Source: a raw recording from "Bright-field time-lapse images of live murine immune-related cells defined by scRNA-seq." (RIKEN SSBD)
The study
The depositors filmed single live mouse cells in bright field, then isolated each with an automated cell picker and assigned its type by single-cell RNA sequencing. One set covers three cell lines (T cell, leukemia, hematopoietic progenitor); the other covers primary peripheral blood mononuclear cells (CD4+ T, CD8+ T and B cells).

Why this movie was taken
It is one of many recordings in a collection pairing live-cell images with sequencing-defined types, and was not chosen for any event. It follows one primary CD8+ T cell. Greyscale transmitted light, Nikon Ti2-E inverted microscope, 20x objective, one focal plane; there is no reporter, and brightness is optical contrast that depends on focus. 30 frames, 1 min apart, 0 to 29 min. The field is 32 x 32 µm, enlarged 4x (bicubic) from 100 x 100 pixels, so shown at 0.08 µm per pixel without added detail; contrast is fixed. The crop appears to be re-centred on the cell in each frame (inferred), so travel across the dish cannot be read. No treatment or control is recorded; medium, temperature and substrate are unknown.

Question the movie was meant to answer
No specific question is recorded; what can be seen of this cell's outline, internal texture and surroundings over 29 min, and what, if anything, changes?

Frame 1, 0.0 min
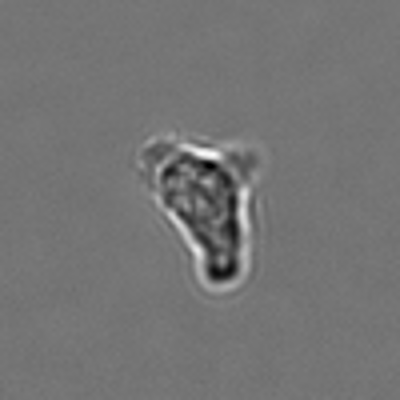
This primary mouse CD8+ T cell is already polarised, in the hand-mirror shape of a crawling lymphocyte, rather than resting as a sphere. Its wide end pushes out two thin, low-contrast sheets, one at each corner, which look like lamellipodia. The opposite end narrows to a compact, rounded, strongly refracting knob about 3 µm across, probably the uropod, and the whole cell is about 12 µm long.

In other T cells, Arp2/3-driven actin assembly spreads such sheets at the front, while RhoA and myosin II contract the rear and push the cell body forward. The nucleus fills most of a lymphocyte, so the mottled texture in the wide part probably comes largely from chromatin and the thin surrounding cytoplasm. The narrow end would then hold the organelles that usually trail behind the nucleus, though nothing here is labelled to prove it.

The cell lies alone, with no neighbour or target touching it, so this polarity does not come from a visible cell contact. Its outline is continuous and free of large blebs, consistent with a living cell. One frame cannot show movement, and re-centring hides travel; the recording can test whether the two sheets persist, compete or retract, and whether the front–rear axis holds or turns.

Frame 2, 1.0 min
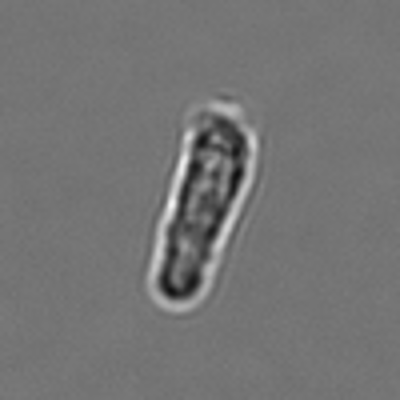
The T cell has resolved its split front into a single one and stretched into a column. Both corner sheets are gone, replaced by one small, thin cap at the leading end. The cell has lengthened from about 12 to 16–17 µm, while its wide part has narrowed by roughly a third. Its long axis has swung some 25–30° toward the side of one former sheet, so that sheet may have won the competition and steered the turn. One-minute sampling cannot trace it into the new cap.

The rear keeps its rounded, refractile end, so polarity reoriented without reversing. Elongation would follow if the front advanced faster than the rear detached or contracted, with cortical actomyosin probably squeezing the flanks. The internal mottling now runs along the column, suggesting that the nucleus has deformed with the cell, although its boundary is not resolved. Shallow indentations toward the rear may mark local cortical contraction. Re-centring still hides whether the cell actually moved forward.

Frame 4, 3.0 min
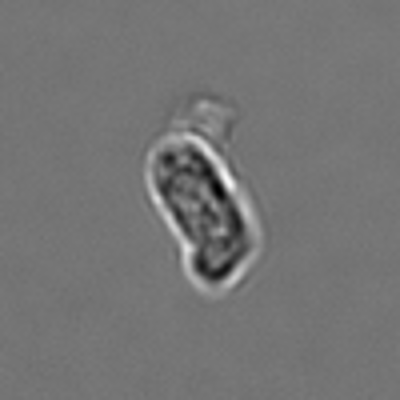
The T cell's rear catches up, then its body swings out of line with its leading sheet. By 2 min the body has shortened to about 11 µm, while the small front cap has spread into a thin, ruffled sheet roughly 4 µm long and 6–7 µm wide. This supports the idea that the earlier column was a stretch with a lagging rear; release of rear adhesions and myosin II contraction probably drew it in.

By 3 min the body has lengthened slightly to 12–13 µm, and its axis has swung about 40–45° from its 1 min direction. The sheet is narrower and sits on one shoulder of the blunt front, so protrusion and body axis no longer match. The sheet may be adherent while the body pivots around it, or it may be withdrawing as a new front forms; re-centring prevents a choice. A notch on one flank sets off the rounded rear, probably through uneven cortical contraction.

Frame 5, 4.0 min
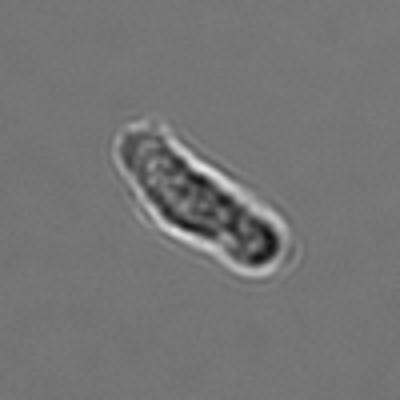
The T cell abandons its off-axis sheet and stretches along the new direction of its body. The sheet beside the front has disappeared apart from small irregularities at that shoulder, while the opposite shoulder has extended into a blunt, lower-contrast cap in line with the body. This favours the earlier idea that the sheet was withdrawing as a new front formed, although it could also have been absorbed into the advancing body. The axis has turned roughly another 30° in the same sense, so the cell is continuing one turn rather than wobbling back.

The body has lengthened from about 12–13 to 15–16 µm and narrowed slightly, a second stretch resembling that at 1 min. Actin assembly has probably moved to the new cap while the rear lags. The rounded rear persists, and the earlier one-sided notch is now a shallow waist in front of it, perhaps where cortical actomyosin tightens behind the nucleus. Front–rear polarity has thus survived the turn.

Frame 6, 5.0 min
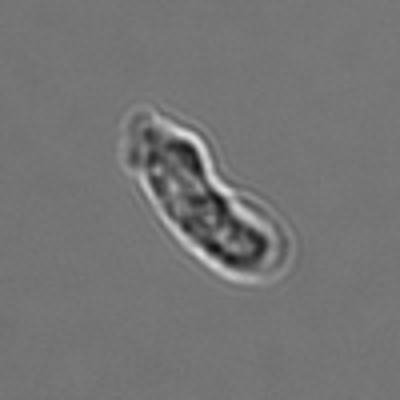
The T cell re-forms a thin leading sheet from its blunt cap and bends, instead of pulling its rear in. The sheet projects about 2 µm and spans roughly 5 µm, with small dark spots that may be ruffles or folds. Actin assembly has probably spread across the cap, supporting the idea that the front had moved there.

Overall length remains about 16–17 µm, so this stretch outlasts the one at 1 min, which had shortened a minute later. The rear is probably still holding on or contracting slowly.

The waist behind the nucleus has smoothed out on its flank, while a deeper notch has opened on the opposite flank near mid-body. This may be a new site of cortical contraction, or passive buckling as the front swings. The front half now angles slightly back against the earlier turn, so that turn has at least paused. The rear has lost some of its strong refraction and gained a pale rim, suggesting flattening, although tilt out of focus could do the same.

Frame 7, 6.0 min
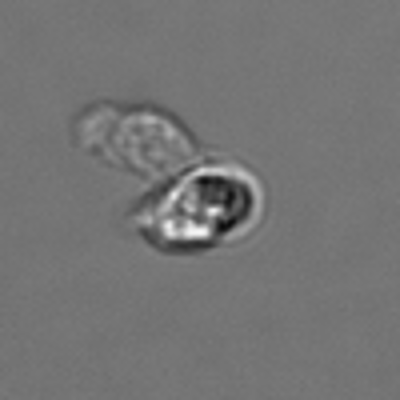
The T cell probably folds or tips into two unequal parts within a minute, although this frame alone cannot prove that both belong to one cell. One part is a pale, mottled oval about 5 µm wide, whose faint sheet at the far end points much as the earlier front did. The other is a thick, strongly refracting body about 10 by 7 µm, with a tapered tip at one end. On this reading the front has flattened or lifted while the rear contracted and heaped up, and the unchanged overall span of about 16–17 µm fits.

The separate contours leave a second, overlapping cell possible. It seems less likely, because the field around the cell was empty at 5 min: a newcomer would have had to cover some 14 µm within a minute, about the average of fast-crawling naive T cells on ICAM-1 (PMC10562802). Another CD8+ T cell in this collection shows similar paler or reversed-contrast lobes for single frames without a neighbour. Division is improbable because no mitotic rounding preceded this.

Contrast is reversed in the pale oval and in part of the thick body, so focal height contributes. That strengthens tilt as an explanation for the rear's change at 5 min.

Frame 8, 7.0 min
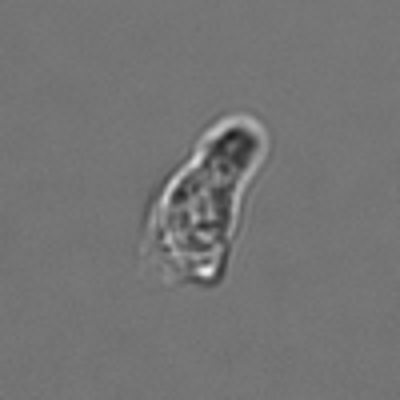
Only one body remains, a polarised T cell that seems to be the thick body of 6 min, now unrolled into a column. It has lengthened from about 10 to 13–14 µm, and its axis has swung roughly 60°. Its rounded, pale-rimmed end persists and is now about 4 µm across, probably the rear. A thin, faint sheet about 2 µm wide fringes the opposite end and one flank, where the tapered tip may have spread by actin-driven protrusion. One corner of that end still shows reversed contrast, so part of it is probably still raised. The mottling is again distributed along the body, as expected if a heaped cell, with its nucleus, has stretched out again.

The pale body has gone without visible debris. If it was this cell's old front, it was withdrawn and replaced by a front in a very different direction. If it was another cell, it must have left the view within a minute, as quickly as it would have had to enter. That double demand favours one cell. The thick body's apparent front and rear of its own keep two possible, so identity with the cell followed up to 5 min is likely but not certain.

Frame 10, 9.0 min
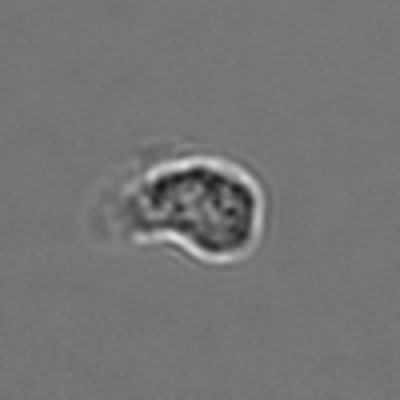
The T cell withdraws its front, gathers into a compact body and then spreads a new front, all within two minutes. By 8 min the fringing sheet is gone, and the cell has shortened from about 13–14 to 11–12 µm as a smooth teardrop. Cortical actomyosin probably tightened while adhesion and protrusion weakened. The teardrop's narrow tip may be a uropod or the remnant of the old front, so the polarity is ambiguous here.

By 9 min a broad, faint sheet extends about 4 µm from one end, probably a lamellipodium formed by renewed actin assembly, with a smaller fringe at one shoulder. The opposite end is wide and rounded, and the mottling fills the body right up to it, so the nucleus may now lie well back. One flank curves inward behind the front, perhaps from bending or local contraction.

Such rapid remodelling shows that this cell can rebuild its whole outline within a minute or two, which adds to the case that the two bodies at 6 min were one cell, without proving it.

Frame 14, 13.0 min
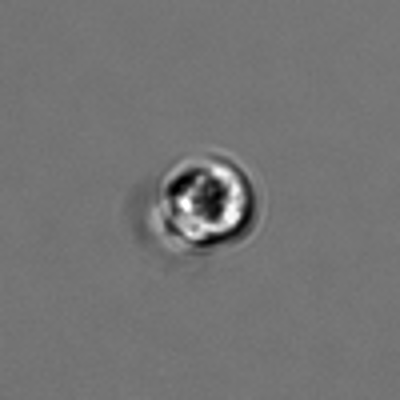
The T cell withdraws its leading sheet, gives up its elongated shape and rounds up, shrinking from a bent body over 10 µm long to a nearly circular profile about 7.5 µm across. By 10 min the broad sheet is reduced to a short remnant, with small fringes elsewhere on the margin, as if protrusion had lost its single dominant site. The body is a broad oval by 11 min, its long axis turned, and shrinks further by 12 min while a narrow, ruffled fringe clings to one side.

Actin-driven spreading has probably weakened while cortical actomyosin tension pulls the cell toward a sphere. At 13 min the mottling gives way abruptly to a strongly refracting ring around a dark centre, suggesting a thicker, less attached cell, although rising or tipping upright would also alter focus. A faint sheet on one side hints that some protrusion persists. The lack of large blebs or fragments gives no clear sign of death, but early shrinkage cannot be excluded; renewed spreading would argue against it.

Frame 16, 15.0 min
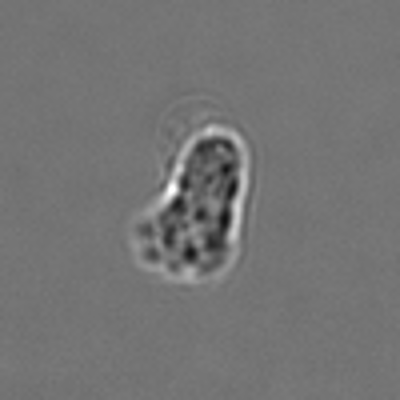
The T cell reverses its rounding and re-polarises within two minutes, which argues against the early shrinkage toward death considered at 13 min. By 14 min it is still compact, an oval of about 7 by 8 µm, with one short spike on its margin. Its fine mottling has returned, as expected if it settled back onto the substrate, although a lower focal height would look similar.

The main shape change comes in the next minute, when the cell stretches to about 12 µm. Its narrow end carries a thin, faint sheet nearly 3 µm long, offset toward one flank, probably a lamellipodium driven by renewed actin assembly. The opposite end widens to about 8 µm and bulges sideways in a low-contrast lobe with dark spots. That lobe may be a second, thicker protrusion or a spread rear, so which end leads is unsettled. The flank curves sharply inward above the lobe, perhaps where cortical actomyosin holds the cell in between two competing ends.

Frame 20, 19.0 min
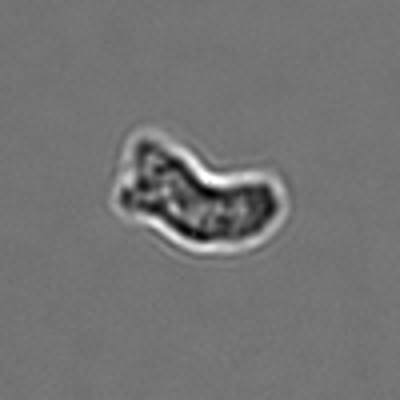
The T cell rounds up again and then rebuilds an elongated, polarised shape, so rounding looks like a reversible step in how this cell reorients. By 16 min both competing ends have gone and the cell is a disc about 8 µm across, as expected if adhesion weakened and cortical actomyosin tension took over. A column tipped upright would look similar.

At 17 min the still-round body sends out one thin, pointed sheet about 3 µm long, probably a new actin-driven lamellipodium. It does not set the axis: by 18 min it has gone, and the cell is about 13 µm long, roughly perpendicular to it, with a low-contrast, lobed skirt at the wider end.

By 19 min the body is narrower, about 14 µm long and sharply bent. One end splits into two lobes, recalling the divided front at 0 min, while the other is smooth and blunt. The lobed end probably leads and derives from the skirt, but re-centring hides travel. The mottling follows the bend, suggesting that the nucleus deforms too.

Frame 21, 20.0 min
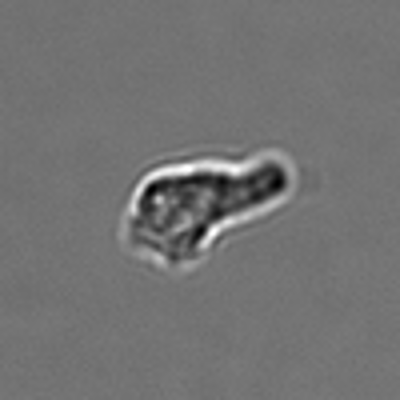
The T cell settles into a clear front–rear shape and swings its front to one side. The blunt end seen at 19 min has narrowed from about 4.5 to 3 µm and now forms a stalk 5–6 µm long, while the lobed end has widened to about 7 µm. This hand-mirror form, much like that at 0 min, supports the lobed end as the front and makes the narrow end a probable uropod, squeezed by RhoA–myosin II contraction. A very faint outline now extends 2–3 µm behind the stalk, perhaps a thin membrane tail drawn out from the uropod, though debris or an optical fringe is possible.

The two lobes have given way to one low-contrast, scalloped margin, probably a lamellipodium, facing roughly 60° away from the earlier lobes. The body's bend has reversed as well: the flank that bulged outward is now the hollow one, as expected if the front is steering toward that side. The coarse mottling now lies mainly in the wide part, so the nucleus has probably shifted forward, leaving mostly cytoplasm in the stalk. Overall length stays near 14 µm, so the cell has redistributed its contents rather than stretched.

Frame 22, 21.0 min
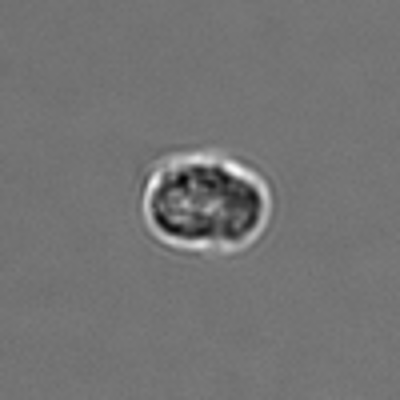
The T cell collapses its hand-mirror shape within a minute, withdrawing both the broad front and the rear stalk into a compact oval. It shortens from about 14 to 10 µm and is now about 8 µm wide, a third rounding after those at 13 and 16 min, though less complete. Release of rear adhesions with myosin II contraction would draw in the stalk, while loss of actin assembly would remove the scalloped sheet. The front swing at 20 min therefore did not lead to a lasting axis.

The mottling stays sharp, without the dark centre and refracting ring of 13 min, so the cell probably remains partly spread near the focal plane. A pale crease and small marginal notch set off one end. This may be the retracted stalk or a folded surface; nothing suggests division. A faint, irregular fringe along the flank opposite the former front may be weak new protrusion, but no end clearly leads.

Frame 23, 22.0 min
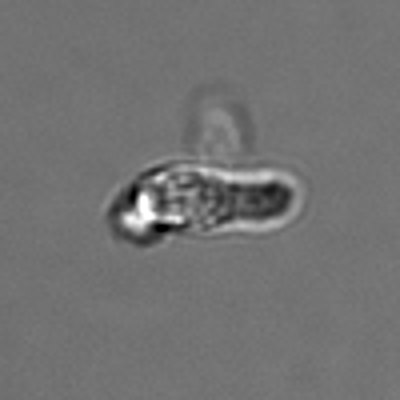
The T cell reverses its third rounding within a minute, stretching from about 10 to 15 µm along roughly the long axis of the oval. The end set off by the crease at 21 min is now a smooth, rounded knob, supporting the idea that the crease marked a retracted stalk or the start of a constriction. The knob is probably the uropod, narrowed by actomyosin, with most of the granular contents ahead of it.

The opposite end shows reversed contrast, a bright core in a dark border, so it has probably lifted out of the focal plane, perhaps as a front not yet adhered. On ICAM-1, polarised naive T cells alternate between attached and detached states (PMC10562802), though the substrate here is unknown. Because both contrasts occur in an apparently continuous body, the reversed contrast at 6 min does not require a second cell.

A very faint, rounded loop about 6 µm long also projects from one flank. It may be a thin, raised lamellipodium competing for the front, and another CD8+ T cell in this collection forms similar loops. A separate object far out of focus would look much the same.

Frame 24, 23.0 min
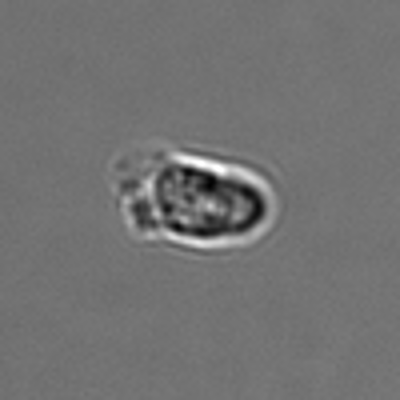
The T cell resolves its ambiguous front into one spread leading sheet and pulls its rear in behind it. The end that looked lifted at 22 min now carries a thin, low-contrast lamellipodium about 3–4 µm long and 8 µm wide, with dark spots that may be ruffles. This supports that end as the front, probably flattened onto the substrate by renewed actin assembly, although the raised part could have been withdrawn and replaced.

The cell has shortened from 15–16 to about 13–14 µm. Its narrow knob has merged into a broad, rounded rear and the waist has gone, as expected if rear adhesions released and myosin II pushed contents forward. This repeats the stretch and rear catch-up of 1–2 min. Inside, a curved boundary separates the mottled region from a clearer rear crescent, perhaps the back of the nucleus with cytoplasm behind.

The faint flank loop has vanished. It may have been a losing protrusion, but a separate object could have left the view.

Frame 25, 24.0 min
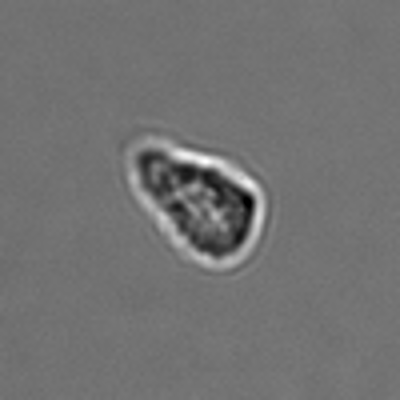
The T cell withdraws its leading sheet and gathers into a smooth teardrop, so the spread front of 23 min lasts no more than a minute or two. No thin sheet remains anywhere on the margin. Actin assembly there has probably dropped, letting cortical tension draw the sheet into the thicker body, although the body could instead have advanced over it. Overall length falls by roughly 2 µm, to about 11–12 µm, and the axis turns by 35–40°.

The former front is now the narrow end, about 4 µm across, while the former rear is the broad end, about 7 µm across, with a blunt corner on one flank. The narrow end could be the remnant of the front or a new uropod in a reversing cell, the same ambiguity as at 8 min. A new sheet at either end would help decide.

Mottling now extends into the wide end, and the clear rear crescent has gone. The nucleus may have slid back, or the crescent's edge may have been only a surface fold.

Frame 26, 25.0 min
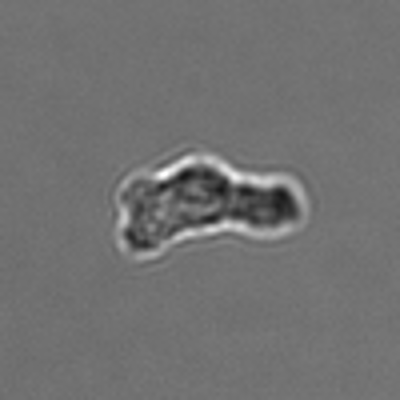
The T cell re-spreads the end that had narrowed at 24 min and draws the opposite end into a stalk, which favours a front remnant over a reversal of polarity. The narrow end has widened from about 4 to 6–7 µm into two low-contrast lobes with a notch between them, probably thin actin-driven protrusions on either side of a momentarily stalled margin, as at 0 and 19 min. Matching the ends assumes a turn of about 40–45°; a larger swing between frames would undo this reading.

The former wide rear is now a blunt stalk about 5 µm long behind a waist, and the cell has lengthened from 11–12 to 14–15 µm. Cortical actomyosin probably tightens at the waist while the rear lags, as in earlier stretches. Just ahead of the waist, one flank bulges around an oval mottled region with curved internal edges, perhaps the nucleus held in front of the constriction, although its boundary is not resolved.

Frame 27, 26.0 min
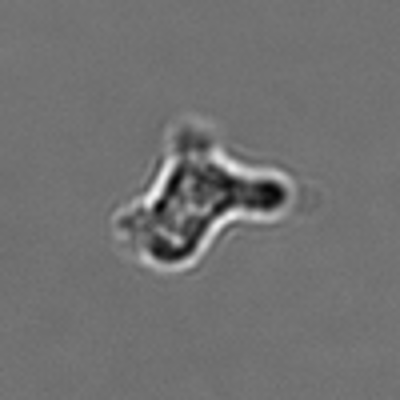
The T cell splits its leading margin between two competing protrusions while tightening its rear stalk. One thin sheet, about 3 µm long, projects sideways near the flank that bulged at 25 min. A smaller, ragged one lies about 9 µm away, nearer the old front. Actin assembly is probably concentrated at these two sites. Their pull may hold taut the smooth, nearly straight edge between them, although cortical actomyosin could also flatten it. One-minute sampling cannot show whether either sheet grew from the earlier lobes.

The stalk has narrowed by about a quarter and ends in a dark, rounded knob, with overall length still 14–15 µm. This supports the stalk as a contracted uropod and the wide end as a divided front, much as at 0 min. The mottling now fills a triangular body ahead of the stalk, so the nucleus probably remains there, though the oval region is no longer distinct. A very faint patch just behind the knob recalls the one behind the stalk at 20 min. Its recurrence in the same place makes a thin tail drawn out by the narrowed rear more likely than unrelated debris, though an optical fringe remains possible.

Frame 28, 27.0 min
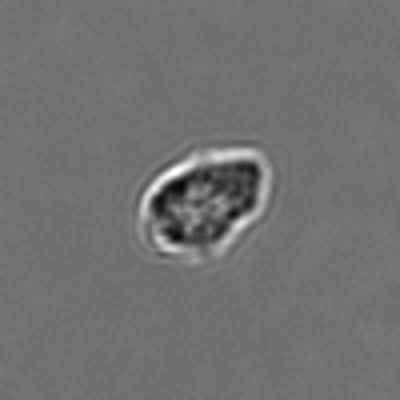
The T cell resolves its two-way competition by withdrawing both sheets and the rear stalk, rather than by letting one sheet win. It gathers within a minute into a compact, slightly angular oval, shortening from 14–15 to about 10–11 µm and measuring about 7 µm across. This is a fourth rounding, incomplete like that at 21 min. Actin assembly at the two fronts has probably dropped while rear adhesions released and actomyosin drew the knob in. The blunt, squared end nearest the former stalk may be its remnant, though a turn between frames could mislead.

The mottling is sharp and fills nearly the whole body, as expected if the nucleus and rear cytoplasm have been packed together while the cell stays near the focal plane. A small gap in the refractile rim on one flank, with a faint fringe nearby, may be weak new protrusion, but no end clearly leads. The faint patch behind the knob is gone, which gives no support to membrane left on the substrate.

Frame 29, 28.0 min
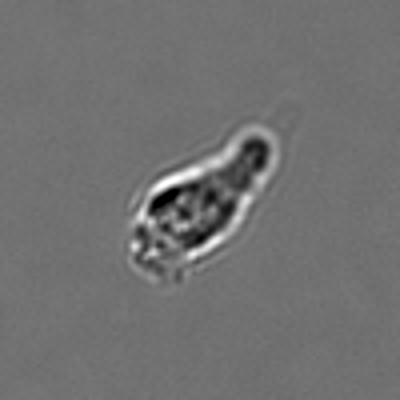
The T cell reverses its fourth rounding within a minute and rebuilds the hand-mirror shape, lengthening from about 10–11 to 14–15 µm as its axis turns only about 10–15°. The squared end of the oval has drawn out into a stalk about 5 µm long with a dark, rounded knob, supporting that end as the remnant of the old rear. Polarity therefore probably survived the rounding, with RhoA–myosin II narrowing the same uropod again.

The opposite end carries a thin, spotted sheet about 3 µm long and 5–6 µm wide, probably a ruffled lamellipodium driven by renewed actin assembly. It lies close to the rim gap and faint fringe of 27 min, so these may have marked its start. The coarse mottling stays in the wide body between sheet and stalk, probably the nucleus.

A very faint outline again extends behind the knob, as at 20 and 26 min, now for about 4 µm. Its third appearance, each time with a narrow stalk, makes a thin membrane tail more likely than unrelated debris, though an out-of-focus optical fringe remains possible.

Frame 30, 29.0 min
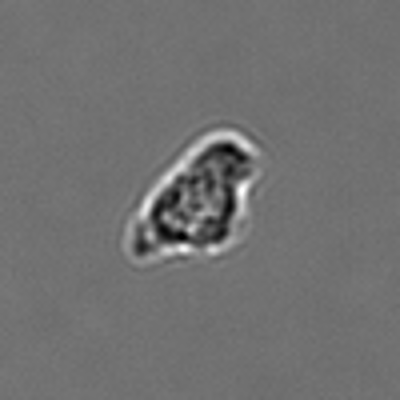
The T cell starts to gather itself in again, withdrawing its lamellipodium and rear stalk together, a fifth shortening but only a partial one. Length drops from 14–15 to about 12–13 µm. The spotted sheet has shrunk to a dark, pointed corner about 2 µm across at one edge of the old front, as expected if actin assembly fell across most of that margin. The narrow knob has merged into a blunt, wider end, with a notch on one flank that may mark the old waist. Rear adhesions probably released while myosin II drew the stalk in.

The coarse mottling, probably mostly nucleus, fills the body between the two ends. The opened rim at the former rear and a faint bulge on the neighbouring flank may be weak new protrusions, so which end will lead is unsettled. The faint outline behind the knob has vanished with the stalk again, fitting either a retracted tail or an optical fringe. The recording ends with the cell still remodelling, without signs of death or division.

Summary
The crawling CD8+ T cell appears to balance two systems: protrusion at a thin leading sheet, probably driven by Arp2/3 actin assembly, and contraction of the rear and flanks, probably by RhoA–myosin II. These roles are known from other T cells (PMC7028084, PMC2808253); nothing is labelled here. The cell began as a hand-mirror with a divided front and a knob-like rear (0 min), stretched to 16–17 µm (1 min), shortened as its rear caught up (2 min), then turned and stretched again (3–5 min). At 6 min two joined or overlapping bodies appeared, and by 7 min only one. With the field empty a minute before and after, one cell that folded or tipped is more likely than a passing neighbour, but identity across that gap is not certain.

The cell then lost its front and rounded up by 13 min and re-polarised by 15 min. It gathered in again at 16, 21 and 27 min, and partly at 29 min. Between these episodes it rebuilt elongated shapes, including hand-mirrors at 20 and 28 min. Polarity was thus repeatedly lost or weakened and restored, probably as adhesion and contractility shifted. Other CD8+ T cells in the collection also round up and re-polarise.

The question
The movie answers this partly. It clearly shows the outline switching between elongated and compact forms within a minute or two: hand-mirror at 0 min, bent with a lobed front at 19, teardrop at 24, gathering in at 29. Thin sheets come and go, and the mottling shifts with the body, although nucleus and cytoplasm cannot be separated. Contrast changes at 6, 13 and 22 min may reflect height as much as structure.

The surroundings stay empty. The only candidates for something else are the pale body at 6 min and the loop at 22, both possibly parts of this cell. A faint outline trails the narrow stalk at 20, 26 and 28 min, perhaps a thin membrane tail. Travel, a stimulus and any CD8-specific behaviour cannot be read. No death or division is seen.

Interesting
1. Polarity may survive incomplete rounding. At 27–28 min the stalk seems to return at its old end after an apparent turn of only 10–15°, so a rear mark, perhaps ERM proteins or the centrosome, might persist. In other T cells, ERM proteins still cluster when microtubule loss prevents a stable uropod (PMC2808253). Confidence is low to moderate, because the cell could turn between frames. Imaging labelled ezrin or centrosomes every few seconds would test it, with myosin inhibition to see whether the mark depends on contraction.

2. Divided fronts do not always yield a winner. At 0–1 min one small cap replaced two sheets, whereas at 26–27 min both sheets were withdrawn. Strong contraction might reset the competition. The shapes are fairly sure, the cause speculative. Actin and myosin reporters, with mild ROCK inhibition, would test whether contraction precedes the loss.

3. Parts of the cell may lift off the substrate. Reversed contrast at 22 min, followed by a spread sheet at 23, suggests a raised front re-attaching, and 6–7 min may be a similar episode. On ICAM-1, polarised naive T cells alternate between adherent and detached states (PMC10562802), but the substrate here is unknown. Confidence is low to moderate. Focal stacks with interference reflection microscopy in an uncropped field would separate lifting, overlap and defocus.

